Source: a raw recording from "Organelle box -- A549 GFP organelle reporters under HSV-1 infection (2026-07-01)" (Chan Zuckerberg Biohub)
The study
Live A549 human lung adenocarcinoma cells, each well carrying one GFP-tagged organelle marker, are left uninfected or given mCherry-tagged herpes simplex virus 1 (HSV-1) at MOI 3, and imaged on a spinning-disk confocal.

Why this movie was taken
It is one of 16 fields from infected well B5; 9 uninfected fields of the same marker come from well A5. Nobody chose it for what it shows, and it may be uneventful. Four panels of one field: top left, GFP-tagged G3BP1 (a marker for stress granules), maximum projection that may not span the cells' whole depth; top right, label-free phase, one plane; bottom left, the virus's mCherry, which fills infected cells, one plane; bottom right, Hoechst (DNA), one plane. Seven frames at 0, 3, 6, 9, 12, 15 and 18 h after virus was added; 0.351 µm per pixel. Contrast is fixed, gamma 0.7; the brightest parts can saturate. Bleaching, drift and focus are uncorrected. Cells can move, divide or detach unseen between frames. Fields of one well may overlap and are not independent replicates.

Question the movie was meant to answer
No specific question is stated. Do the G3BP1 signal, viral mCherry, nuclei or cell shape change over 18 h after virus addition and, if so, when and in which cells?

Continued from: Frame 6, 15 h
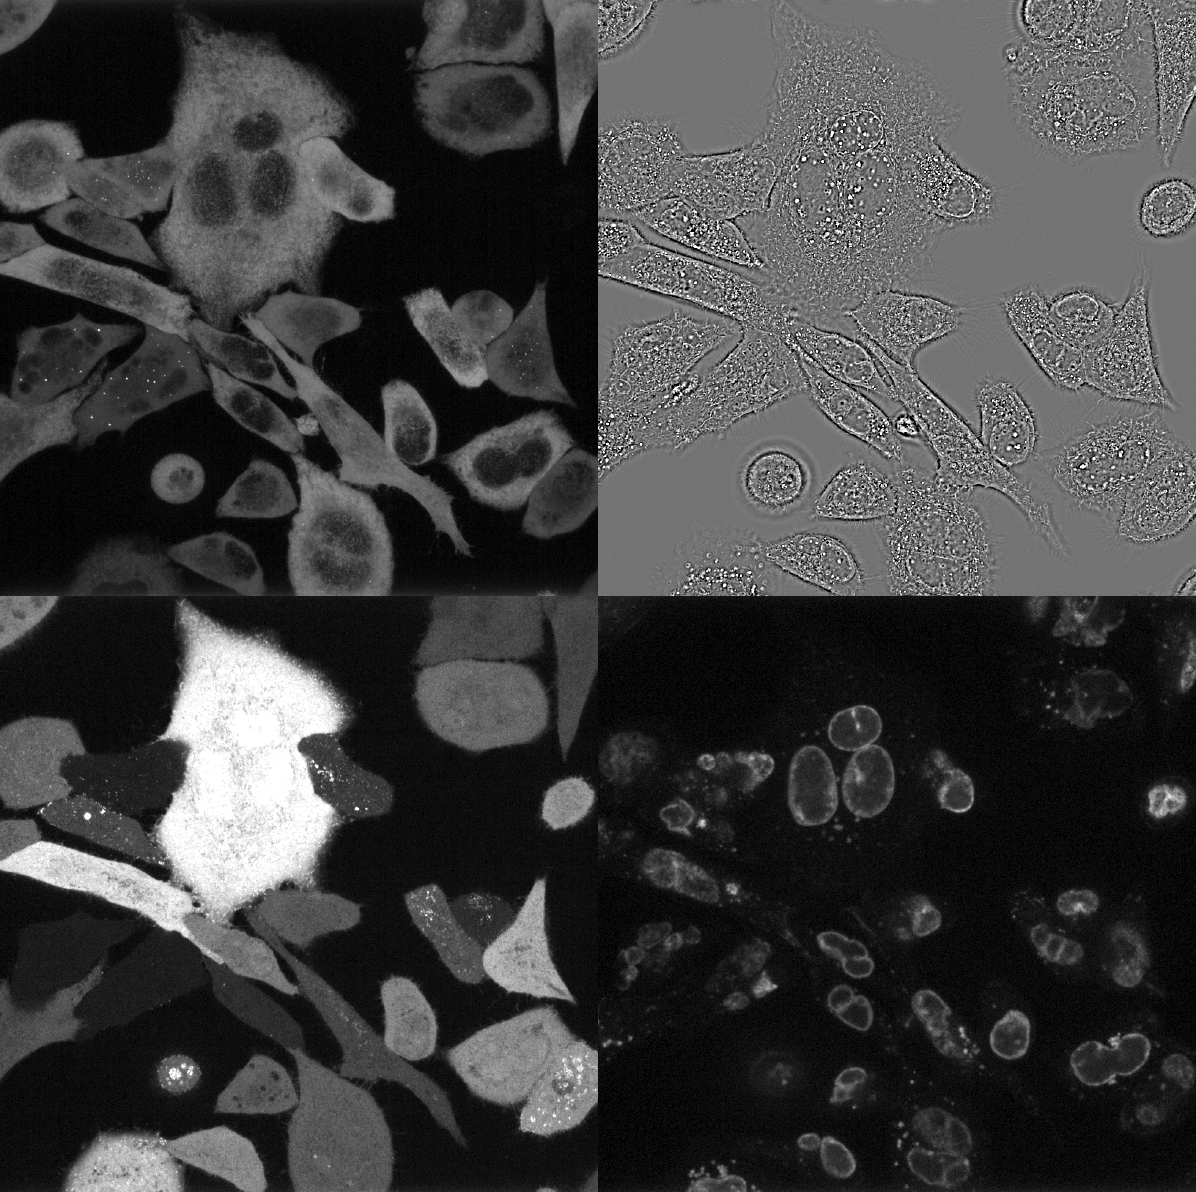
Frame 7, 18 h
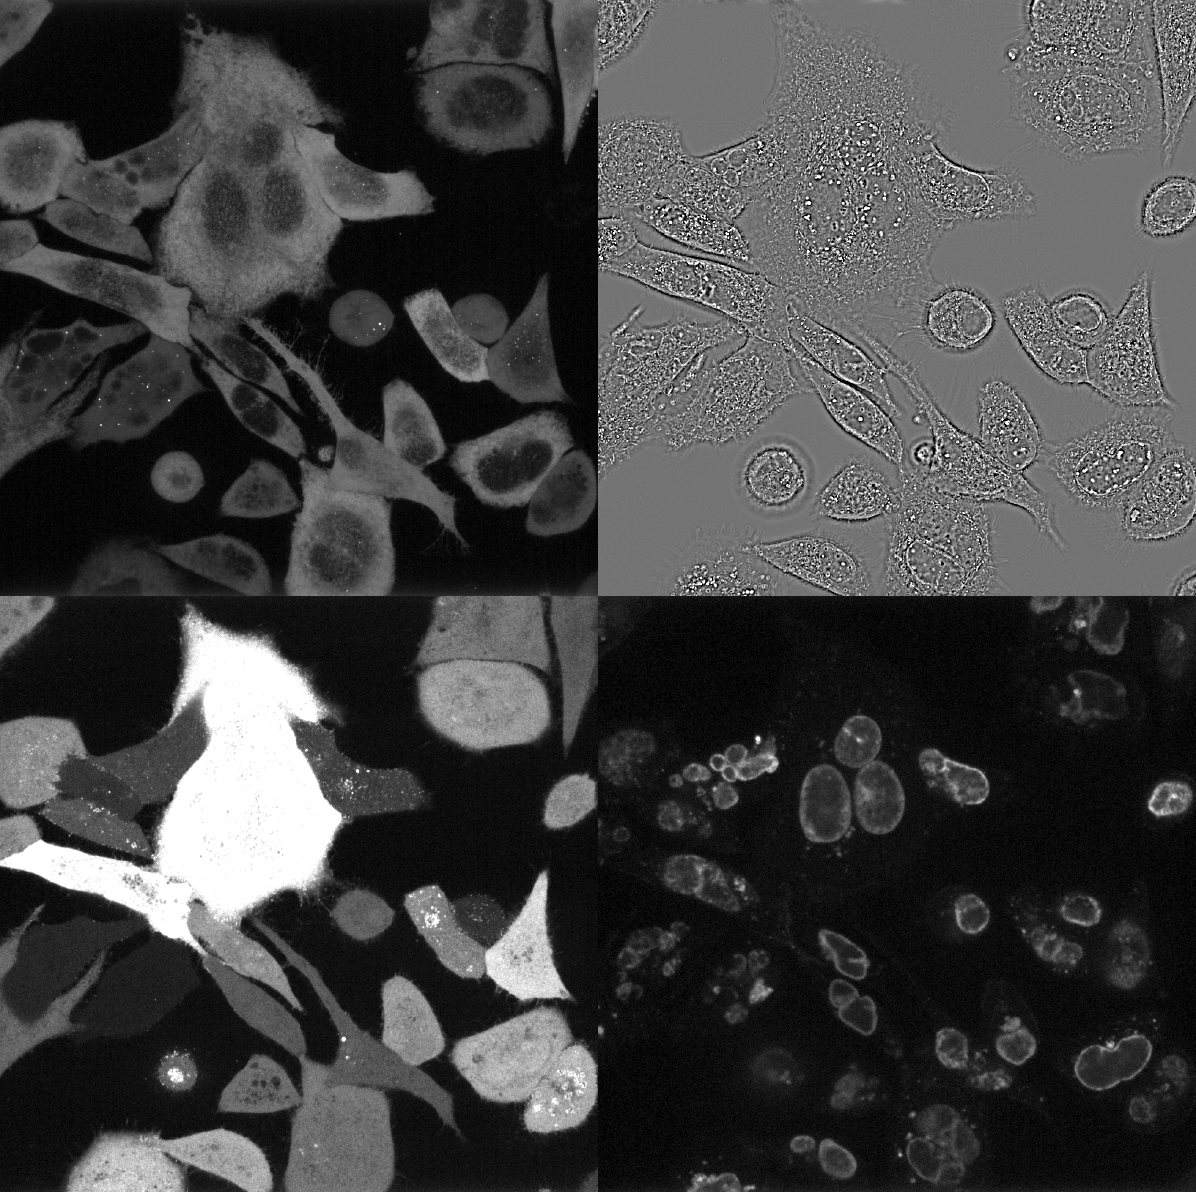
Infection keeps advancing through the field while the most advanced cell stays attached. The polygonal cell is now largely saturated with mCherry and has narrowed as both flanking neighbours spread along it. The two left-flank bodies, products of the earlier abnormal mitosis, now show clear diffuse mCherry at different levels and a cluster of small nuclei. Their G3BP1 puncta, still plain at 15 h, fall to about half as mCherry rises more than threefold, so viral suppression of the response or mRNA decay by vhs may be ending it, though spontaneous recovery fits too. The right-flank cell's diffuse mCherry also rises. The strap-shaped cell farther right gathers mCherry specks into a cluster, possibly virion assembly near the Golgi or lysosomal accumulation.

Rounding recurs late: the moderately mCherry-positive cell below the polygonal one becomes a ball with a few G3BP1 puncta, and a spindle-shaped cell narrows its tail, leaving fibres.

Puncta persist, less prominently, in the two mCherry-poor daughters at left and also in the strongly infected triangular cell. Granules are therefore not confined to cells with little viral protein. Through 18 h this field shows small, patchy probable granules, much denser than in three uninfected fields, so infection of the well is associated with them even though individual cells respond very differently.

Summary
G3BP1 stays dispersed while cells translate normally and can condense with stalled mRNAs into stress granules. In other work HSV-1 activates eIF2α kinases, but wild-type strains F and KOS did not accumulate granules, whereas vhs-defective strains did late in infection (PMC4810271). At 0 h, G3BP1 was diffuse and viral mCherry absent. By 3 h several cells had rounded, and by 6 h most had contracted while weak mCherry appeared in a few. At 9 h the large polygonal cell expressed mCherry strongly, with nuclear foci and Hoechst-stained DNA at the nuclear rims, probably because replication compartments displaced chromatin. Small G3BP1 puncta, probably stress granules, appeared at 9 h mainly in mCherry-poor cells, but from 12 h also in the strongly infected triangular cell. Some cells divided, several abnormally: one left a bridged daughter pair, another several small nuclei. From 12 to 18 h more cells gained mCherry, through slow first infection, secondary spread or both. Many rounded cells respread, and the polygonal cell remained attached at 18 h despite saturating the mCherry channel.

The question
Yes, all four change. Viral mCherry is absent at 0 and 3 h, weak in some cells at 6 h, strong in the polygonal cell at 9 h and widespread by 15–18 h. Nuclear DNA becomes marginated in several cells from 9 h, with a first hint in the right-edge cell at 6 h; uninfected nuclei show no comparable shift. Cells contract at 3–6 h, when G3BP1-expressing cover falls from 65% to 42% of the field while it rises in three uninfected fields, and many respread by 9–15 h. Individual round cells can also be mitotic, as in uninfected wells. G3BP1 forms small, patchy puncta, densest at 12 h (39 per 10,000 µm², against 3–4 in three uninfected fields). Median G3BP1 signal in the cells falls by about a third, against 5% or less in those uninfected fields, so bleaching alone is an unlikely cause; host shutoff could contribute. Fields come from one well per condition, and three-hour gaps limit cell tracking.

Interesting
1. Probable granules are infection-associated but only loosely tied to reporter level. They begin in mCherry-poor cells, yet the triangular cell gains about ten as its mCherry surges, while the polygonal cell never forms any clearly. Confidence is high for the pattern, low for its cause. Stain for eIF2α phosphorylation, a second granule protein and ICP4, challenge with arsenite, and compare PKR-null cells with parental cells.

2. Mitosis may hold infection back. The bridged daughters at left stay weakly mCherry-positive from 9 to 18 h, while other cells brighten manyfold, matching reports that most infected cells passing through mitosis become nonpermissive (PMC5750403). Both also keep puncta. Confidence is moderate for the division, low for the link, with one pair. Image every 10 minutes with a cell-cycle reporter.

3. DNA margination can precede strong mCherry. At 9 h several weakly mCherry-positive cells already have rimmed nuclei, so the reporter may lag behind genome replication. Confidence is moderate, as lobed nuclei and single-plane imaging complicate this. Label ICP8 and replicated viral DNA, and block viral polymerase.

4. Some cells gather mCherry into bright specks while diffuse signal stays low. The lower-left round cell does so from 9 h, consolidating the specks by 15 h. Stalled infection, protein aggregation, virion assembly or lysosomal uptake would fit. Confidence is high that specks differ between cells, low for the mechanism. Identify the tag, stain capsids and LAMP1, and use correlative electron microscopy.

